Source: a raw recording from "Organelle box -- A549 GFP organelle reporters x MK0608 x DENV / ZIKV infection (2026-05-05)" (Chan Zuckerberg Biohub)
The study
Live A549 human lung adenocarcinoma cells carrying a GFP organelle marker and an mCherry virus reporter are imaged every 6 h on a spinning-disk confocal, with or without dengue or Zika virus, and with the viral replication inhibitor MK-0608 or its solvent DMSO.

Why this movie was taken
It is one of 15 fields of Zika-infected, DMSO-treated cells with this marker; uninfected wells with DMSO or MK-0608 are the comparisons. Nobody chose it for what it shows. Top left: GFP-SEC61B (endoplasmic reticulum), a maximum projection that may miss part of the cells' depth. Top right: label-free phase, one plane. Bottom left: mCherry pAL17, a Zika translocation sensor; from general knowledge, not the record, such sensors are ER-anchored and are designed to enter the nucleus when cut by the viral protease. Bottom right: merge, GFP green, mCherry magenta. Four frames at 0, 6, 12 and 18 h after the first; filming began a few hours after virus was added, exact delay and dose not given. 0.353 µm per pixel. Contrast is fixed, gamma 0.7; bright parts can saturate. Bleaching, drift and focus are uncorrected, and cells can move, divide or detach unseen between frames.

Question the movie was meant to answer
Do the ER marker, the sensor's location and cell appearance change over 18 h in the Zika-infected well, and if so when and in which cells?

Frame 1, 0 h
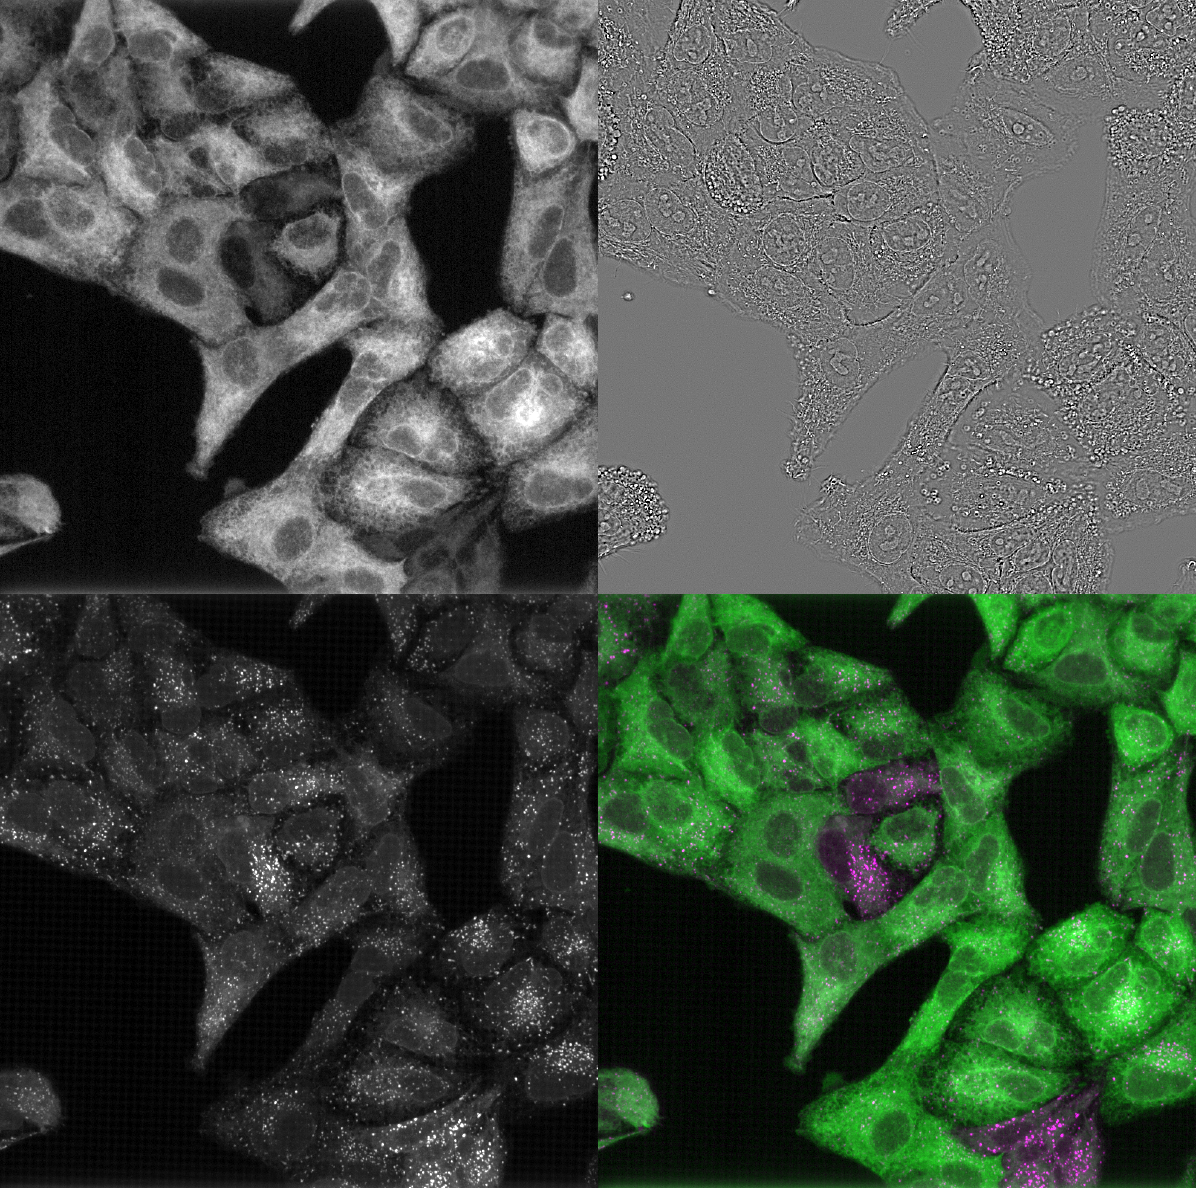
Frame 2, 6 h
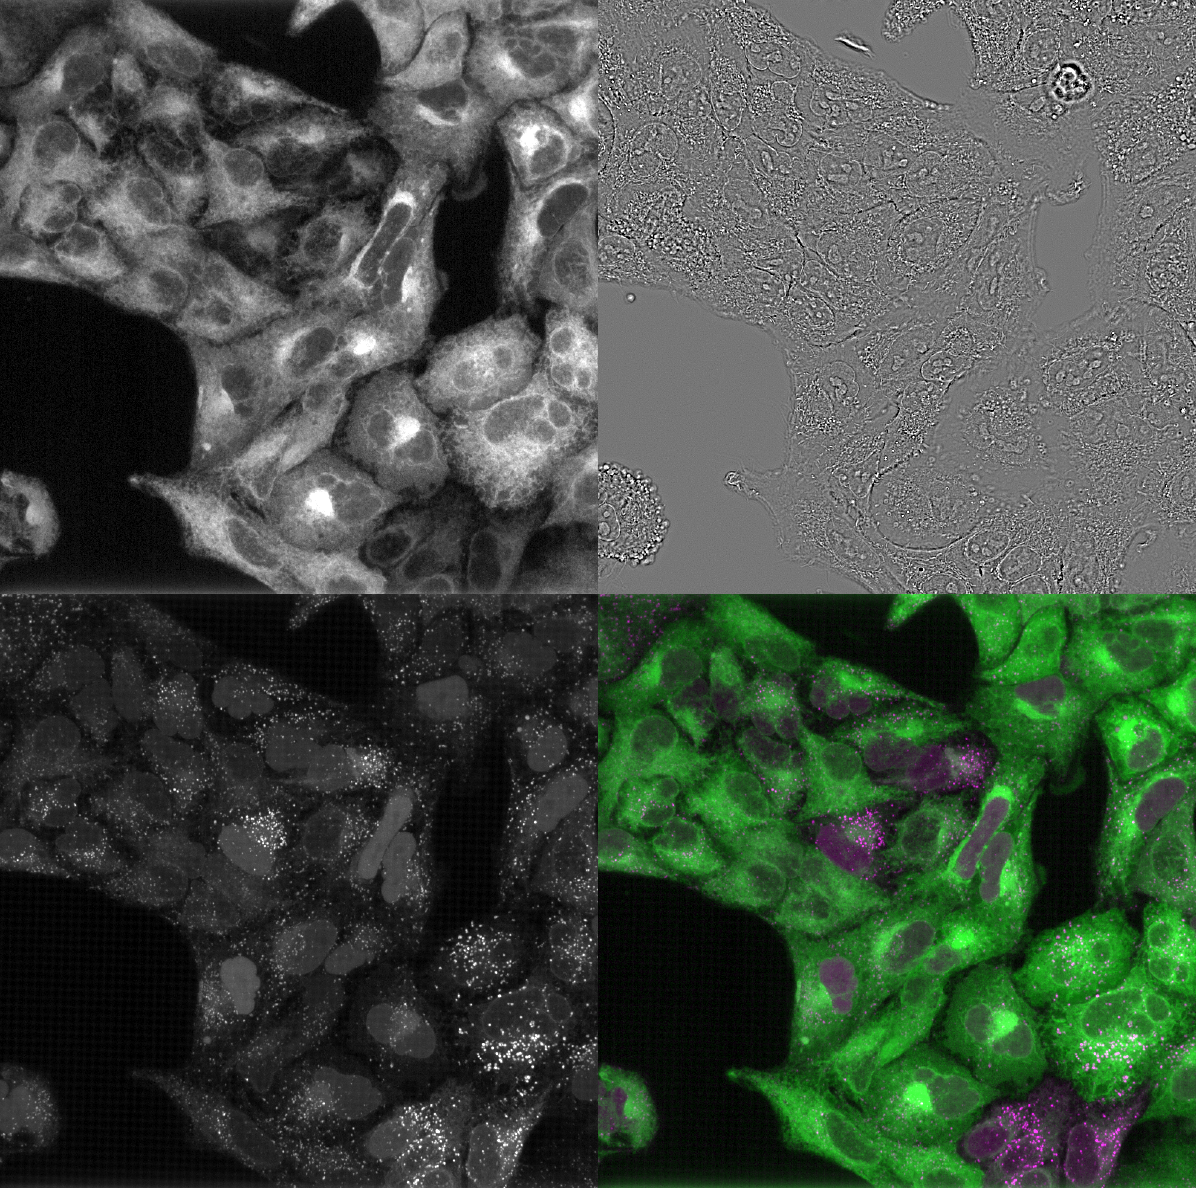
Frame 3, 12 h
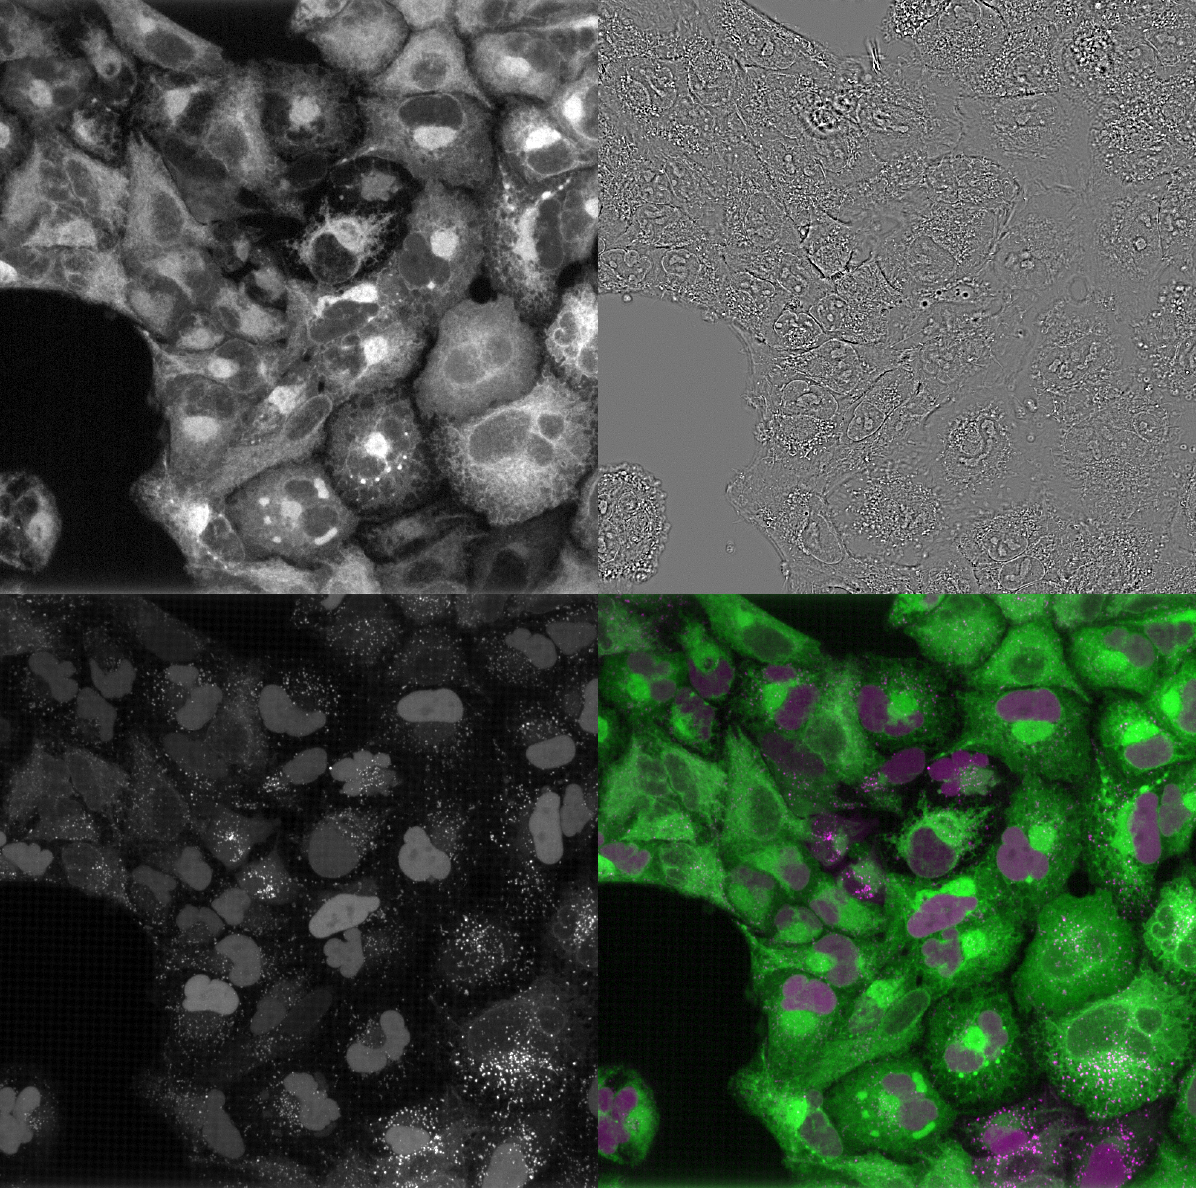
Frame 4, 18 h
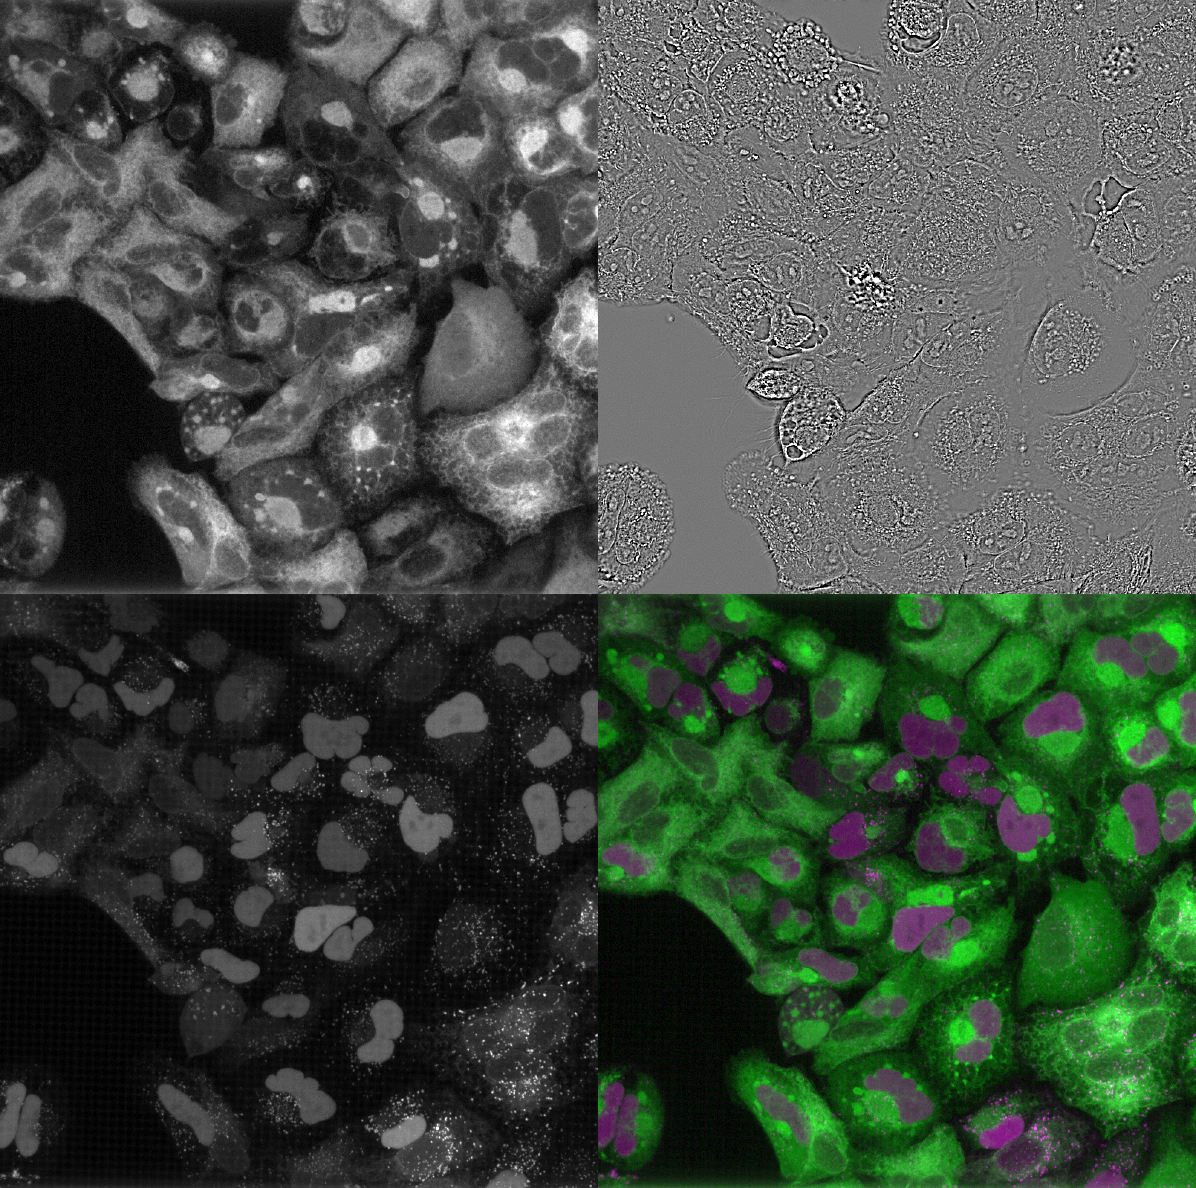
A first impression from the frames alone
ER mass appears to go from one body to several and back to one with satellites. The frames show one compact SEC61B mass at 6 h, several separate bodies at 12 h, and a large mass with small scattered globules at 18 h. One-way coalescence would explain only the second step. The first step suggests fission, dissolution and new nucleation, or bodies moving out of one stack, so the mass may behave more like a dynamic or phase-like membrane body than a fixed replication compartment. Identity across 6 h gaps is moderately secure because the neighbours stay in place. Reporter aggregation remains possible.

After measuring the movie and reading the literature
Smaller ER clumps come and go around one
In one Zika-infected cell a dense clump of endoplasmic reticulum beside the nucleus is present at 6, 12 and 18 h, while five smaller clumps appear around it by 12 h and mostly disappear by 18 h; whether they split off, formed separately or merged back was not filmed.

What cannot be decided comes first. There are no frames between the 6 h points, no 3D stack, no bleaching and no viral stain, so fission, new formation and merging are all unfilmed.

What is seen, in one cell: at 6 h a single dense SEC61B mass sits in the notch of the nucleus (137 µm2, a third of it saturated). At 12 h a mass is still there, smaller (81 µm2) but with the same red-puncta density, and five satellites totalling 84 µm2 surround it. At 18 h the central mass is about 200 µm2 with lobes touching it and only about 18 µm2 remains outside. So the first reader's 'one, several, one' becomes 'one, one plus satellites, one larger plus fewer satellites'. The loss of satellites and growth of the centre hold at six thresholds.

Several measurements cut against a tidy merging story. From 6 to 12 h the centre loses at least 318 units of GFP while satellites gain about 250, which shedding would also give. From 12 to 18 h the total balances only with a moving baseline; with a fixed one it falls 12-30%, and the centre dims. In a second cell, in field E4_12, satellites appear at 12 h and become fewer, but the centre shrinks from 113 to 61 µm2. Its lack of central loss before 12 h is weak evidence, because the 6 h value is clipped.

The sequence is not general. Of 12 informally followed cells with one mass at 6 h, 3 had several satellites at 12 h, 1 only at 18 h and 8 kept essentially one mass. Satellites were seen in all three other infected fields, weakly in one, and in neither uninfected field, but every infected field is from one well and the automatic count of small bodies did not separate conditions. Large bodies did: 11-26 against 1-2 in the last frame. A maximum projection could hide links or bodies lying over the mass. The rounded comparison cell appears to be dying.

The nearest opened paper, PMC10754076, filmed Zika-infected HeLa cells: compartments of 50-300 µm2 with or without smaller ones, multisite growth, merging and convergence, and rare division. Its rates allow most satellites to arise without fission, but not the two bars without merging. No paper accompanies the record.

I favour this known process (about 55% for the full account), with shedding (18%) and dispersal (15%) open. A dynamic ER body is supported, but that is already described for replication compartments; a phase-like state is untested. What is left is that satellites are first seen after the main mass in a minority of cells. Minute-scale 3D imaging with bleaching of one satellite, then dsRNA staining, would decide.

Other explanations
1. Fission or shedding from the 6 h mass, about 18%. For: centre falls from >=522 to 204 units, satellites gain 257. Against: satellites are puncta-poor, but puncta may be another organelle lying over the mass, so weak. In E4_12 satellites appeared without measured central loss, but its 6 h value is clipped (178 px) and outlines differ, so also weak. Division is rarely recorded in print.
2. Satellites shrink or disperse into the ER instead of merging, about 15%. For: fixed-baseline totals fall 12-30%; E4_12 centre shrinks. Against: the target's centre grows as they vanish.
3. Projection: bodies joined outside the filmed depth, or hidden over or under the mass at 6 or 18 h, about 7%. Thin ER links are likely and unresolved.
4. GFP-SEC61B aggregation or stacked ER without a viral role, about 3%. Large bodies are rare in two uninfected fields with the same marker; satellites also carry diffuse mCherry, and red/GFP in smooth bodies (about 0.08-0.10 at 12 h, about 0.05 at 18 h) is not one fixed bleed-through ratio. Partial bleed-through and virus-promoted stacking remain possible.
5. Cell mix-up, focus change or early death, about 2%. Death is likely for the rounded cell, not the target, which stays spread with a bright nucleus.
Complete dissolution of the 6 h mass is contradicted at the sampled times; dissolution and re-formation within a gap is untested.

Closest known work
PMC10754076 (opened, text only), nearest: ZIKV-infected HeLa, ER marker, live imaging every 2 min and 2 h. Perinuclear main compartments of 50-300 µm2 'with or without' smaller ones <50 µm2; multisite clusters grow, merge and converge; 'division event of RCs has been rarely recorded'. Captions of Figures 2A and 2G suggest they show this. Same: size classes, layout, small bodies vanishing while a large centre remains. Differs: A549, SEC61B, 6 h frames. Left as new: only that satellites are first seen after a main mass, in 3 of 12 followed cells, and that one centre shrinks afterwards.
PMC9640912 (opened, passages): ER-anchored protease reporter, live DENV; perinuclear ER signal rises; no count of bodies in what I read.
PMC13517270 (opened, passages): ZIKV NS3 builds compartment-like ER structures; no live fission or fusion in what I read.
PMC13577408 (opened, passages): atlastin-2 in infected A549, fixed cells and electron microscopy; not this dynamic.
PMC7708840 (abstract only): ZIKV induces dense central ER matrices.

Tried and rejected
- My earlier claim that GFP is conserved from 12 to 18 h: withdrawn as evidence of merging; it holds only with a moving baseline.
- E4_12 as a full second example: narrowed; it shows the appearance and reduction of satellites, not central growth.
- Automatic count of satellite-size bodies (3-27 µm2): did not separate clearly (last frame 9.3-13.4 infected, 6.0-6.4 uninfected per 10,000 µm2; but 6.4-8.8 infected at 0 h and up to 10.1 uninfected). It also missed the two bars in the target, so it failed its positive control. Infection-specificity of satellites rests on eye.
- Puncta as a tag: supports persistence, weak on fission.
- Rounded gap-edge cell as the same process: rejected, it looks like cell death.
- A check printed nothing; rerun as a check.

